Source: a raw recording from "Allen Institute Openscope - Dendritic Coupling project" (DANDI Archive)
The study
The authors image awake, head-fixed mice, free to run on a wheel, at two depths of visual cortex at once with a dual-beam two-photon mesoscope. They ask whether coupling between apical dendrites and cell bodies of pyramidal neurons depends on how well visual input matches predictions. Mice were habituated to Gabor-patch sequences and natural movies, whose patterns were violated in later sessions.

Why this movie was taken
It is one of many recordings in the collection, not picked for any event; this clip has no violations. Female mouse 647715 (Rbp4-Cre;Camk2a-tTA;Ai93, 153 days old), lateromedial visual area; GCaMP6f in layer 5 pyramidal neurons, brighter when calcium rises with activity. Left: nominal depth 40 µm, aimed at apical dendrites. Right: 358 µm, aimed at cell bodies. A bright cell can ghost at the same spot in the other panel (crosstalk). Blank screen 0 to 9.9 s, then Gabor sequences to 50.1 s (four 0.3 s images, 0.3 s blank, every 1.5 s). Mean running speed per 2.5 s is 0 to 2 cm/s. Recorded at 9.5 Hz, 3 raw frames averaged per frame (160 frames, about 0.31 s apart), so faster changes are blurred. Motion-corrected and denoised by the authors; fixed contrast set separately per panel. Scale not recorded; orientation may be rotated or mirrored.

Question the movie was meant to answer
Does calcium activity in the dendrite and cell-body planes change between blank screen and regular Gabor sequences, and is it related between the planes?

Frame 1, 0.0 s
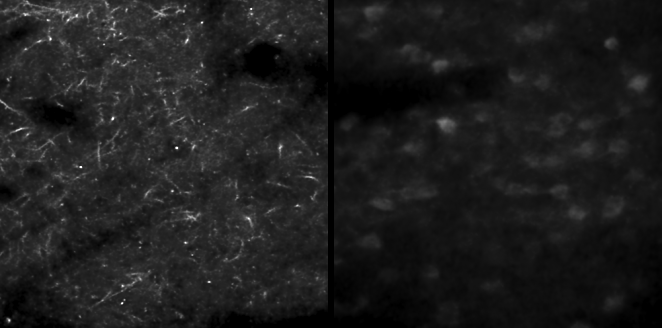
Layer 5 pyramidal neurons span these two planes: their cell bodies lie in the deep plane, and each normally sends an apical dendrite up to branch into a tuft near the pia. In other work, the basal dendrites and soma collect much of the feedforward input, while the tuft receives feedback that may carry predictions. Back-propagating spikes and dendritic calcium spikes can link the two compartments, and GCaMP6f reports the calcium that either admits. The experiment asks whether activity in each plane changes when Gabor sequences replace the blank screen, and whether the planes change together.

In the superficial plane, tuft branches run as short segments where they cross the optical section, and the scattered puncta are probably branches cut end-on or spines. Somata in the deep plane are mostly dim, several as rings because GCaMP6f is largely kept out of the nucleus, so calcium there looks low, with a few brighter cells that could be active or simply express more indicator. Blood vessels, which lack the indicator, probably leave the dark gaps in both planes. The screen is blank, so this is a spontaneous baseline; one frame cannot separate activity from expression, nor match a tuft to its soma.

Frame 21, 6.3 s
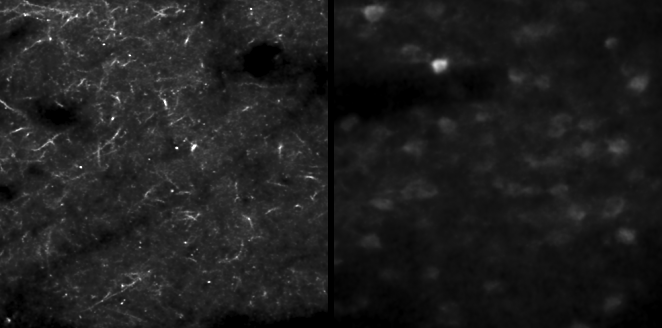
Individual layer 5 neurons are firing sparsely while the screen is still blank, so this baseline is not silent. The soma just below the large dark vessel-like gap, bright at the start, had dimmed by 0.9 s, so its brightness was the tail of a calcium transient rather than high expression. At 2.2 to 2.8 s two other somata rise strongly together and the soma across the gap rises weakly, so some spontaneous activity is shared. The soma across the gap brightens more at 4.1 s, sinks by 5.4 s and rises again by 6.3 s, probably two bursts of spikes with calcium cleared in between. Two more somata have brightened by 6.3 s, one of them barely visible before, while most neighbours stayed dim.

In the tuft plane, a forked segment and a second low branch flash together at 2.5 s, with the shared somatic rise, and a few other short branches brighten at 6.0 to 6.3 s while most of the arbor stays steady. No bright soma lies at the matching spots, so crosstalk is unlikely for the clearest. Back-propagating spikes or local dendritic events could explain them; coincidence in time does not show that these branches belong to the active somata.

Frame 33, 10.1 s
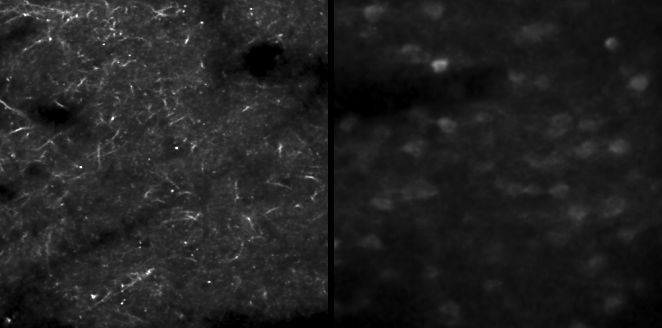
Layer 5 somata keep firing in scattered episodes up to the end of the blank period, and both planes begin to brighten as the first Gabor appears. The soma beside the vessel-like gap dims at 6.9 s, is bright again at 7.6 to 8.2 s, then fades, which fits the earlier guess of repeated bursts. The soma low in the deep plane that was bright at 6.3 s is almost dark by 7.6 s, and the brightest tuft branches have faded by 6.9 s, so those were brief transients.

Over 9.1 to 9.5 s, just before the Gabors start, at least three separate somata brighten together while two tuft sites flare, then the somata dim by 10.1 s. The stimulus cannot have caused this; shared spontaneous input or arousal might have, or chance.

At 10.1 s a long tuft branch and a nearby spot brighten, with no bright somata at the matching spots. The diffuse background of both planes also steps up, which may be an early visual response in out-of-focus cells and processes; one frame after onset cannot decide.

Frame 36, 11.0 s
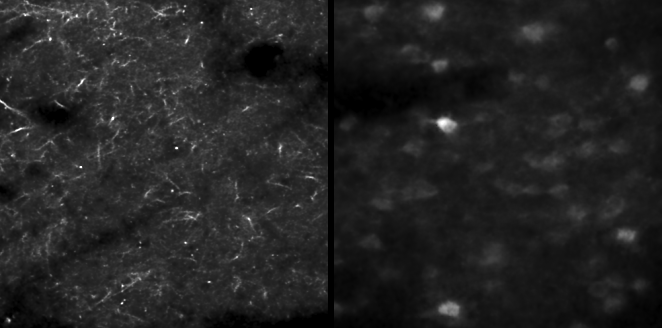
The first Gabor sequence drives a broad rise in both planes, the clearest stimulus-linked change so far. The diffuse deep-plane background climbs from 10.1 s and peaks at 10.7 to 11.0 s, and the tuft background rises too, to a plateau by 10.4 s; both steps exceed any change of similar length during the blank. Crosstalk carries about a tenth of deep signal, too little to explain the whole superficial rise, so many weakly active processes and out-of-focus cells probably take part.

On top of this, the soma just below the vessel-like gap, dim through 10.4 s, lights up sharply by 10.7 s and is brighter still at 11.0 s, when its proximal dendrites show faintly. At least four well-separated somata climb over the same frames, while the cell across the gap and a few others fade. The delay of 0.5 s or more after onset could mean tuning to a later Gabor, or summed spikes over the sequence; repeats must decide.

In the tuft plane, the long branch stays bright at 10.4 s but fades by 10.7 s, as the somata rise, and two other branches brighten by 11.0 s. Individual branches are thus active in turn on top of the plane-wide rise.

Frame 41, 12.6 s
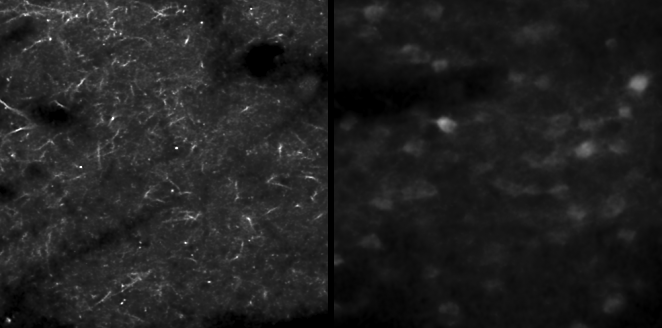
The second Gabor sequence recalls few of the layer 5 neurons that answered the first, and the plane-wide rise subsides. The deep background falls back most of the way by 12.3 s while the tuft background stays raised longer; adaptation, or a response to the change from blank screen, could explain this. The soma below the vessel-like gap decays from its 11.0 s peak but shows a small new rise at 12.3 s, about 0.9 s into the second sequence, near the phase at which it fired in the first. The lowest bright soma and the one near the lateral edge simply fade.

Other cells take over: two somata jump by 11.3 s, around the blank between sequences. One is back near baseline by 12.3 s; the other, the edge cell, keeps some brightness, probably through slow calcium decay. Another lights up only at 12.6 s.

In the tuft plane, two thick converging branches beside a small vessel-like gap and nearby segments brighten together at 11.3 s, then fade by about 12.3 s. They probably belong to one tuft sharing a regenerative calcium event or back-propagating burst. The edge cell jumps in the same frame, a coincidence that alone cannot identify a parent.

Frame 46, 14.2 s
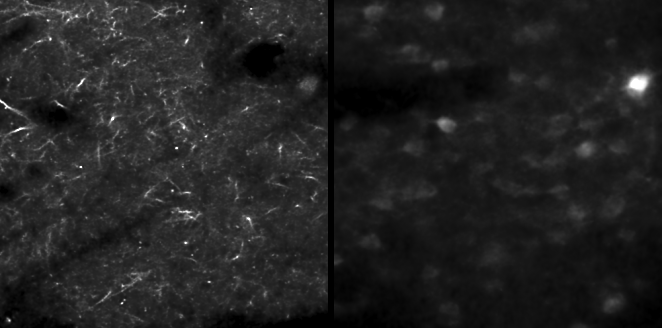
Layer 5 firing stays distributed through the third Gabor sequence, with most cells active one after another rather than as a fixed group. A soma among the dim cells peaks at 12.9 s, then declines steadily, as expected for a brief burst followed by slow calcium clearance. A low soma near the edge rises briefly at 13.6 s. The edge cell holds a moderate level until 13.6 s, then climbs over two frames to become the brightest in the plane at 14.2 s, probably through sustained or repeated spiking. The soma below the vessel-like gap rises again, modestly, from 13.2 to 13.9 s, before fading by 14.2 s. It has now risen 0.3 to 1.1 s into each of the first three sequences, so a graded sequence response becomes likelier.

In the tuft plane, a forked dendrite and nearby short segments brighten together at 13.9 s, probably a shared dendritic event; the fork is still bright at 14.2 s while a neighbour fades. The converging branches beside the small vessel-like gap also begin to climb, as the edge cell does, though shared timing does not prove kinship. The round glow at the edge cell's matching superficial spot strengthens with it and is probably crosstalk.

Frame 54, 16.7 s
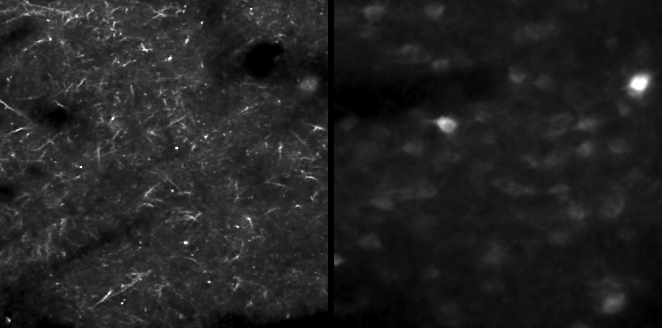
Several branches around a small vessel-like gap in the tuft plane flare and fade together, the clearest shared dendritic event so far. Two thicker converging branches and nearby shorter segments, the group that lit up at 11.3 s, brighten at 14.5 s, dip at 14.8 s, peak at 15.4 s and are near baseline by 16.7 s. Their matched double rise suggests one tuft, its connections out of the optical section, invaded by repeated bursts or dendritic calcium spikes. The edge cell is at the display ceiling, but its fainter superficial ghost shows the same two rises, at 14.5 and 15.4 s, and a longer plateau. With the shared rise at 11.3 s this makes the edge cell a candidate parent, though it lies almost the whole field away. Other tuft spots brighten only at 16.4 to 16.7 s, so the plane does not act as a unit.

In the deep plane, the soma below the large vessel-like gap has a modest peak at 15.1 s and rises strongly over 16.4 to 16.7 s, so it has now risen within each of five sequences, at varied strength. A low soma near the edge jumps at 16.7 s.

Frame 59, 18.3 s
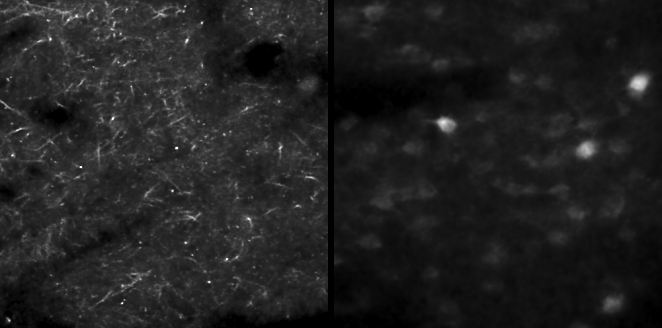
Layer 5 firing passes to yet another set of neurons as the fifth Gabor sequence gives way to the sixth, except for one cell that answers both. The soma below the large vessel-like gap peaks at 17.0 s, dips at 17.3 s and rises again to 18.0 s, about 0.6 s into the new sequence, so it probably bursts once per sequence rather than firing on. A diffuse patch across the deep plane from the edge cell brightens over 17.0 to 17.3 s, and a small soma below the dim group follows at 17.3 s; both are fading by 18.0 s. Another soma in that group climbs over 17.7 to 18.0 s, shortly after the sixth sequence begins, and levels off by 18.3 s. The low soma near the edge also dips and recovers, while the edge cell declines.

In the tuft plane, one stretch of a long oblique branch flares at 17.0 s and is near baseline by 17.7 s, with no bright soma at its matching spot. This could be a local dendritic event or part of an invaded tuft. The round superficial glow dims with the edge cell, supporting crosstalk.

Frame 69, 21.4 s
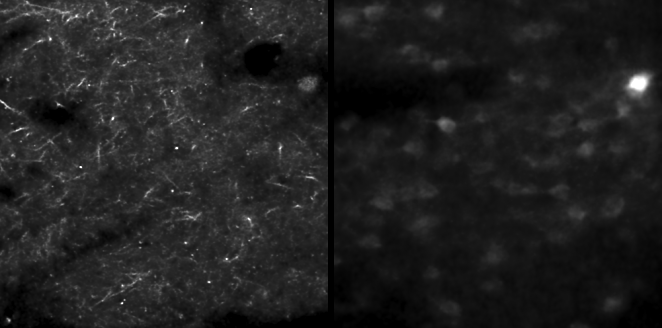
Most of the layer 5 somata that were active earlier now clear their calcium, until one neuron fires a strong new burst. The soma in the dim group decays steadily from 18.3 s, and the low soma near the edge fades too. The soma below the large vessel-like gap falls to 19.2 s, then rises again over 19.5 to 19.9 s, 0.6 to 1.0 s into the seventh sequence, as in the sequences before. It gives no clear rise by 21.4 s in the eighth, its first miss. Around the eighth sequence's onset, at 20.2 to 20.5 s, a diffuse low patch and a few dim somata brighten; some probably lie partly out of focus.

The edge cell sinks until 20.8 s, then climbs steeply to the display ceiling at 21.4 s, with faint processes nearby. Its earlier climb came at a similar phase, about 1 s into the third sequence, but two climbs in eight sequences prove little.

In the tuft plane, a hooked branch flares at 20.8 s and fades by 21.4 s, without a bright soma at its matching spot: probably a brief dendritic event. The round superficial glow again strengthens with the edge cell, further evidence of crosstalk rather than tuft coupling.

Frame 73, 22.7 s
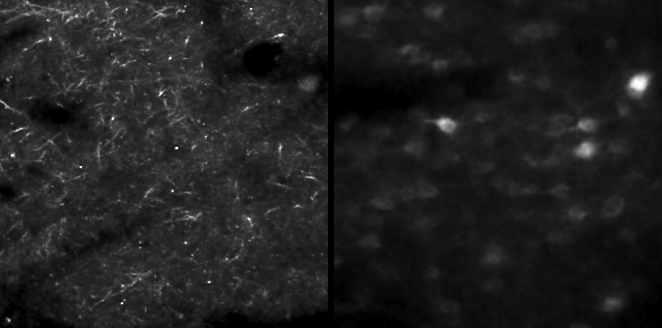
A subset of layer 5 neurons fires midway through the ninth Gabor sequence, which began near 21.9 s, and one repeats its usual phase. The soma below the large vessel-like gap rises sharply at 22.7 s, about 0.8 s after onset, with a proximal process showing. It has risen in the middle or later part of eight of the nine sequences, though weakly in several, and fired no comparable burst between 0.9 s and the end of the blank screen. A visual response of variable size, perhaps to a Gabor in mid-sequence, is now the best reading. A low soma also rises modestly.

In the dim group, one soma jumps at 22.4 s and holds; its neighbour follows a frame later, so they are not strictly synchronous. The edge cell peaks near 21.7 s, then eases, and its superficial glow weakens too, as crosstalk would.

In the tuft plane, a branch beside the large dark vessel in that plane and a separate short segment flare at 22.7 s. No bright soma lies at matching spots, so these are probably dendritic events. The vessel-side branch starts in the same frame as the soma below the gap; one shared frame cannot establish coupling.

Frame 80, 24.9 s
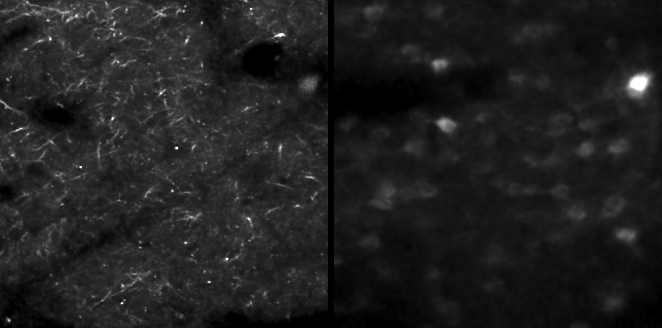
Layer 5 activity passes to a new set of neurons late in the tenth Gabor sequence, which began near 23.4 s, while one cell again follows the stimulus. The soma below the large vessel-like gap peaks at 23.0 s, falls by 23.6 s and rises afresh to 24.3 s, 0.9 s into this sequence, then declines. Separate bursts in successive sequences fit better than continued firing. The two active somata in the dim group lose most of their calcium by 24.0 s, as after brief bursts. A diffuse low patch brightens at 23.6 to 24.0 s and fades slowly.

Over 24.6 to 24.9 s, the cell across the gap, a low soma and the edge cell all rise, with a weaker soma joining at 24.9 s. The last Gabor or its offset might recruit them, but so could shared spontaneous input, as at 9.5 s.

In the tuft plane, a low segment flares at 23.3 s and upper branches at 24.3 s, each briefly and without matching bright somata. The branch beside the large vessel peaks at 23.0 and again rises at 24.0 s, both with the soma below the gap, which makes that cell a candidate parent. Its next flare, at 24.9 s, comes while this soma is declining, so the match is incomplete.

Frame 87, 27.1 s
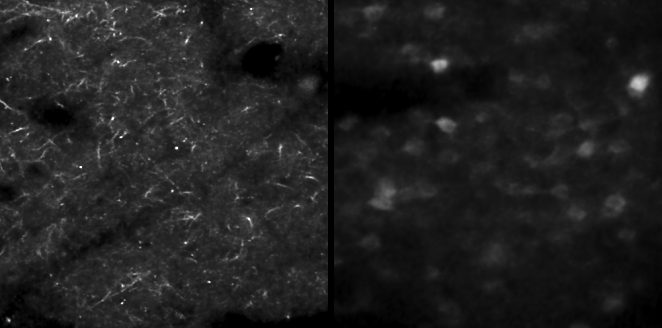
Layer 5 somata mostly clear calcium during the eleventh Gabor sequence, then a different subset becomes active in the twelfth, which began near 26.4 s. The low soma fades almost to baseline and the edge cell declines from about 25.5 s, so the joint rise at 24.6 to 24.9 s does not recur a sequence later. At 26.8 s the diffuse low patch and a ring-shaped soma brighten; the ring's dark centre fits calcium reported in cytoplasm around an indicator-poor nucleus. The cell across the large vessel-like gap, which peaked at 25.2 s, fires again at 27.1 s, about 0.7 s into the sequence, so its phase is not fixed. The soma below the gap skips the eleventh sequence and begins only a small rise at 27.1 s, so its response to the sequence is not reliable.

In the tuft plane, the branch beside the large vessel is quiet by 25.5 s, as this soma is. A curved branch brightens at 25.5 s and again over 26.8 to 27.1 s, probably two dendritic events. Only the second accompanies new somatic activity, so its coupling remains unproven. The superficial glow fades with the edge cell, again as crosstalk would.

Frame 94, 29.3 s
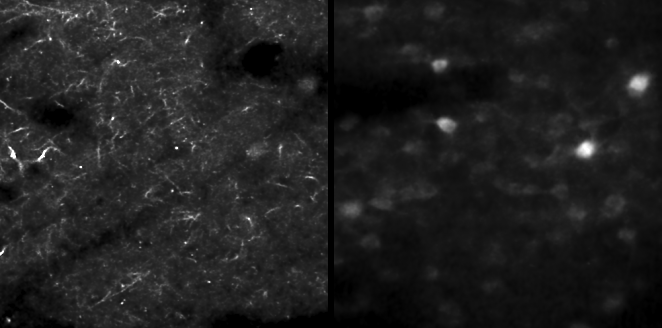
Layer 5 activity concentrates in a few somata that fire again, while a second tuft twice produces a strong event in step with one of them. A soma in the dim group climbs over 27.4 to 27.7 s, showing basal processes, eases by 28.7 s and jumps again at 29.3 s, probably two bursts. The ring-shaped soma peaks near 27.7 to 28.4 s and fades, and a soma beside the diffuse patch flashes at 27.4 s. The soma below the large vessel-like gap has a small peak near 27.7 s and a strong one at 29.0 s, both about 1 s into their sequences, which further supports a variable response to the stimulus.

In the tuft plane, two thick branches rise at 27.7 s, are nearly quiet by 28.4 to 28.7 s and flare harder at 29.3 s. They are separate from the pair that flared at 14.5 s, which stays dark. Both flares begin with a jump in the dim-group soma, which makes it a candidate parent, but it lies most of the field away, so an oblique apical trunk or shared input would be needed. A round glow at that soma's matching superficial spot is probably crosstalk.

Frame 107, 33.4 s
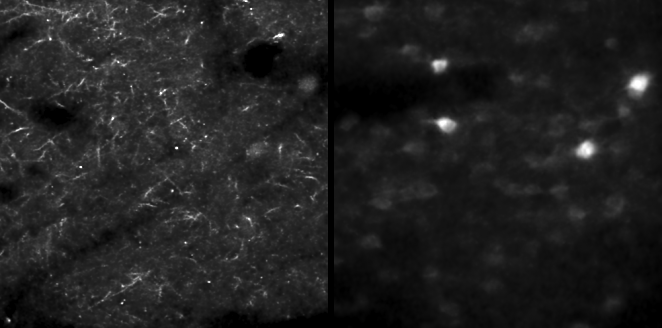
A few layer 5 neurons dominate by renewing their activity, and one does so with nearly every sequence. The soma below the large vessel-like gap peaks at 30.3, 31.8 and 33.4 s, each about 0.9 to 1.0 s into the fourteenth to sixteenth sequences, with partial clearance in between and a process showing at 33.4 s. Peaks spaced by one sequence point to the Gabors as the drive. The cell across the gap jumps at 32.8 s. The edge cell climbs from 32.2 s, late in the fifteenth sequence, and peaks near 32.5 s, when its superficial glow also strengthens, again as crosstalk would.

In the tuft plane, a low cluster of curved branches flares at 29.9 s, upper branches at 31.5 s and the branch beside the large vessel at 33.4 s, together with the soma below the gap. The second tuft, active at 27.7 and 29.3 s, flares again at 32.2 to 32.5 s and fades by 32.8 s. The dim-group soma jumps with it for the third time, strengthening its candidacy, although its rise at 30.6 s brought no flare. These three flares fell around the inter-sequence blank, perhaps an unreliable offset response.

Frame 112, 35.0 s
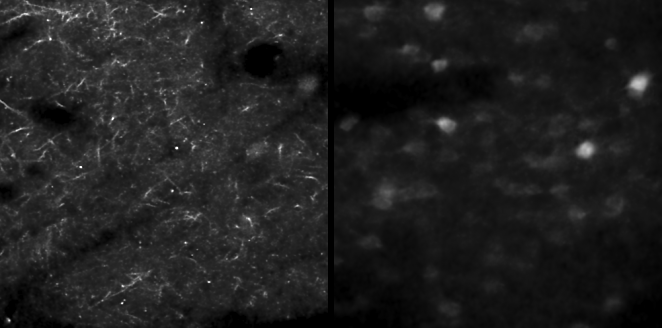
Groups of cells in the two planes become active in close succession. At 33.7 s, scattered tuft branches, from the middle of the field down to its lower part, flare together and are near baseline by 34.0 s. The rest of the arbor stays steady, so a shared dendritic event in one wide tuft, or several tufts, is more likely than tissue movement. It falls in the blank after the sixteenth sequence, so an offset response is possible, but one event cannot test it.

In the deep plane, several previously dim layer 5 somata brighten over 34.0 to 34.4 s, mostly beyond the large vessel-like gap plus one near the opposite edge, then ease. The soma near the opposite edge already begins to rise at 33.7 s, with the tuft event, and the others follow early in the seventeenth sequence. An onset response or shared spontaneous input could explain them; the order cannot show that dendrites drove them.

The somata that dominated earlier mostly clear calcium. The soma below the gap rises again from 34.7 to 35.0 s, about 1 s into the seventeenth sequence, weakly but at its usual phase. A diffuse low patch brightens at 35.0 s.

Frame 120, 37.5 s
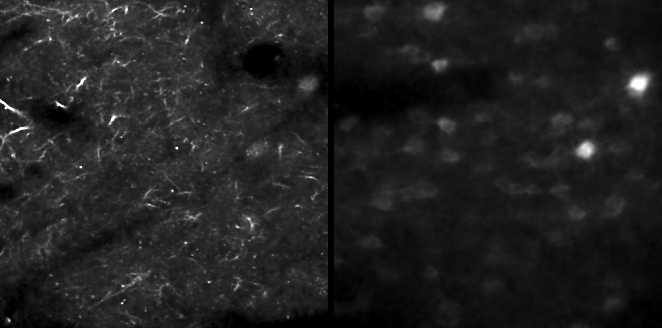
Two separate tufts flare within a second, which shows that the thick branches in this part of the plane do not all belong together. The second tuft flares at 36.9 s, near the nineteenth onset, as the dim-group soma climbs over 36.6 to 36.9 s, their fourth joint event. The converging branches around the small vessel-like gap, last strongly active at 15.4 s, brighten modestly at 35.9 to 36.2 s, settle, then flare strongly at 37.5 s, about 0.6 s into the nineteenth sequence. Their matched repeats again suggest one tuft. The edge cell's ghost also rises at 36.2 s and from 37.5 s, so that cell remains a candidate parent, though several of its bursts in between brought no clear flare. Upper branches flare at 35.9 s and fade by 36.6 s.

In the deep plane, the edge cell and the cell across the large gap are both brighter by 35.6 s, soon after the eighteenth onset. This is earlier than several of the edge cell's previous climbs, arguing against a fixed late-sequence response. The soma below the gap rises only faintly in the eighteenth sequence and not by 37.5 s in the nineteenth, so its response weakens. A soma near the far upper edge rises at 37.2 to 37.5 s.

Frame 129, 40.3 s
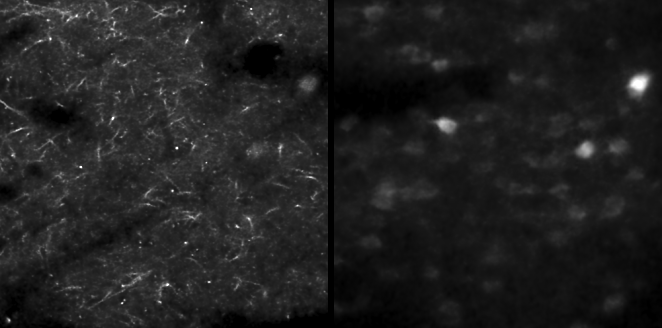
Two layer 5 neurons sustain high calcium while others fire briefly, until the balance shifts again early in the twenty-first Gabor sequence, which began near 39.9 s. The edge cell and the dim-group soma stay bright through the whole twentieth sequence, probably through further spikes rather than slow clearance alone. The dim-group soma then fades by 40.3 s, as the soma below the large vessel-like gap brightens sharply with a process showing, and the dim-group soma's neighbour, up since 40.0 s, stays raised. The soma below the gap was almost silent in the nineteenth and twentieth sequences and now rises about 0.4 s after onset, earlier than usual, so its response varies in both size and timing. The diffuse low patch peaks at 39.1 s and fades slowly.

In the tuft plane, the converging branches around the small vessel-like gap lose most of their calcium by 38.5 s while the edge cell persists, as a tuft that follows only some of its soma's activity would. The second tuft flares at 39.1 s, when the dim-group soma is near its brightest. Small segments flare at separate sites at 39.4 and 39.7 s; the branch beside the large vessel is among them, one frame or more before the soma below the gap rises.

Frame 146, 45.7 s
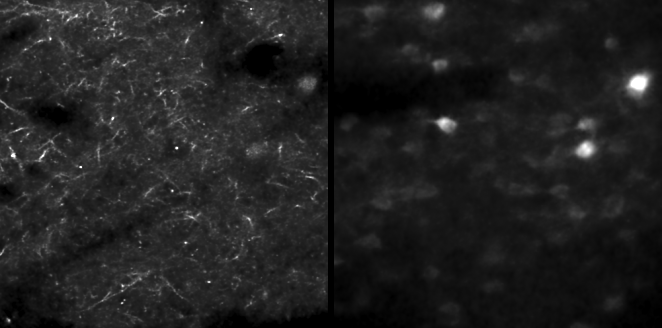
Several layer 5 neurons that had been active in turn now become active together, late in the twenty-fourth Gabor sequence. Most of the rise comes at 45.4 s, about 1 s after onset and mostly before the last Gabor ends, in the soma below the large vessel-like gap, a small soma beside the dim-group cell and one near the far upper edge; the edge cell and dim-group soma follow at 45.7 s. An offset response therefore cannot explain the earliest of these. The soma below the gap also jumps at 43.5 to 43.8 s, in the twenty-third sequence, so it is back at its usual phase.

In the tuft plane, the upper branches that flared at 35.9 s do so again at 41.9 to 42.2 s, together with lower branches. The upper-edge soma makes its strongest jump yet in the same frame, and a low soma and others rise too, so this event spans both planes. The upper-edge soma rises again at 45.4 s without those branches, so shared input is at least as likely as parentage. A low oblique branch flares at 43.8 s. The second tuft flares from 45.7 s as the dim-group soma rises, though that soma's rises at 41.3 and 44.4 s brought little or none. The branch beside the large vessel flares at 43.5 and 45.4 s, both with the soma below the gap.

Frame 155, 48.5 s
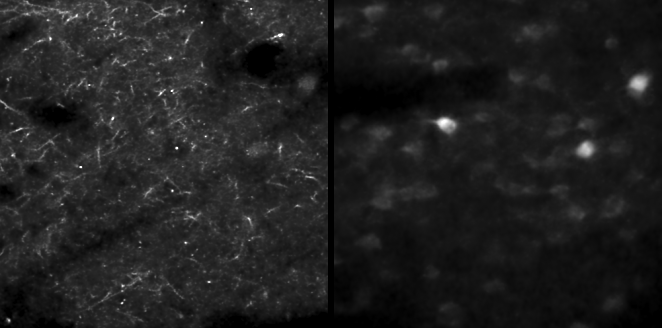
The shared activity at 45.7 s breaks up, and layer 5 neurons return to separate courses. The edge cell peaks at 46.0 s and then clears calcium, while the upper-edge soma and the small soma beside the dim-group cell fade by about 46.7 s. They do not brighten together again at the next sequence boundary, near 47.4 s, so the joint rise was not a regular response. The soma below the large vessel-like gap, by contrast, peaks at 47.0 and 48.5 s, about 1.1 s into the twenty-fifth and twenty-sixth sequences, continuing its run of one burst per sequence. A low soma flashes only at 46.7 s.

In the tuft plane, the second tuft peaks at 46.0 s, settles, then flares again at 47.3 to 47.6 s and fades by 47.9 s. The dim-group soma rises, dips and rises again in the same frames, so the pairing seen since 27.7 s holds, and one neuron or one shared input is a better account than chance. Both flares fall near sequence boundaries, as most of its earlier ones did. The branch beside the large vessel also brightens at 47.0 and 48.2 s, with the soma below the gap.

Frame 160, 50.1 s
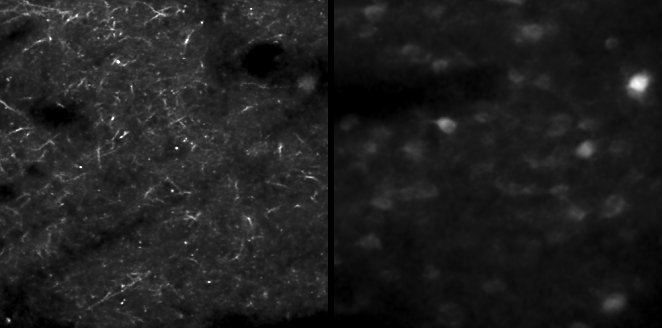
Layer 5 activity changes hands once more during the last Gabor sequence, which began near 48.9 s. The soma below the large vessel-like gap clears calcium quickly to 49.2 s and then shows only a slight rise at 49.8 s, so its response to this sequence is weak. The dim-group soma fades gradually, and the second tuft stays quiet with it. The edge cell climbs from 49.5 s to a high level at 49.8 to 50.1 s, late in the sequence, and a dim soma peaks at 49.5 s. A low soma near the edge jumps only at 49.8 s.

In the tuft plane, the upper branches active at 35.9 and 41.9 s begin to brighten at 49.2 s, flare together at 49.5 s and largely fade by 50.1 s, probably a shared dendritic event in one tuft. The low soma follows too late to be their obvious source; the edge cell rises alongside but outlasts them.

Over the clip, both planes show more calcium events during Gabors than during the blank, and the background of both rises at the first sequence and then settles. Activity stays sparse throughout, and only some tuft groups can be tied, tentatively, to a soma.

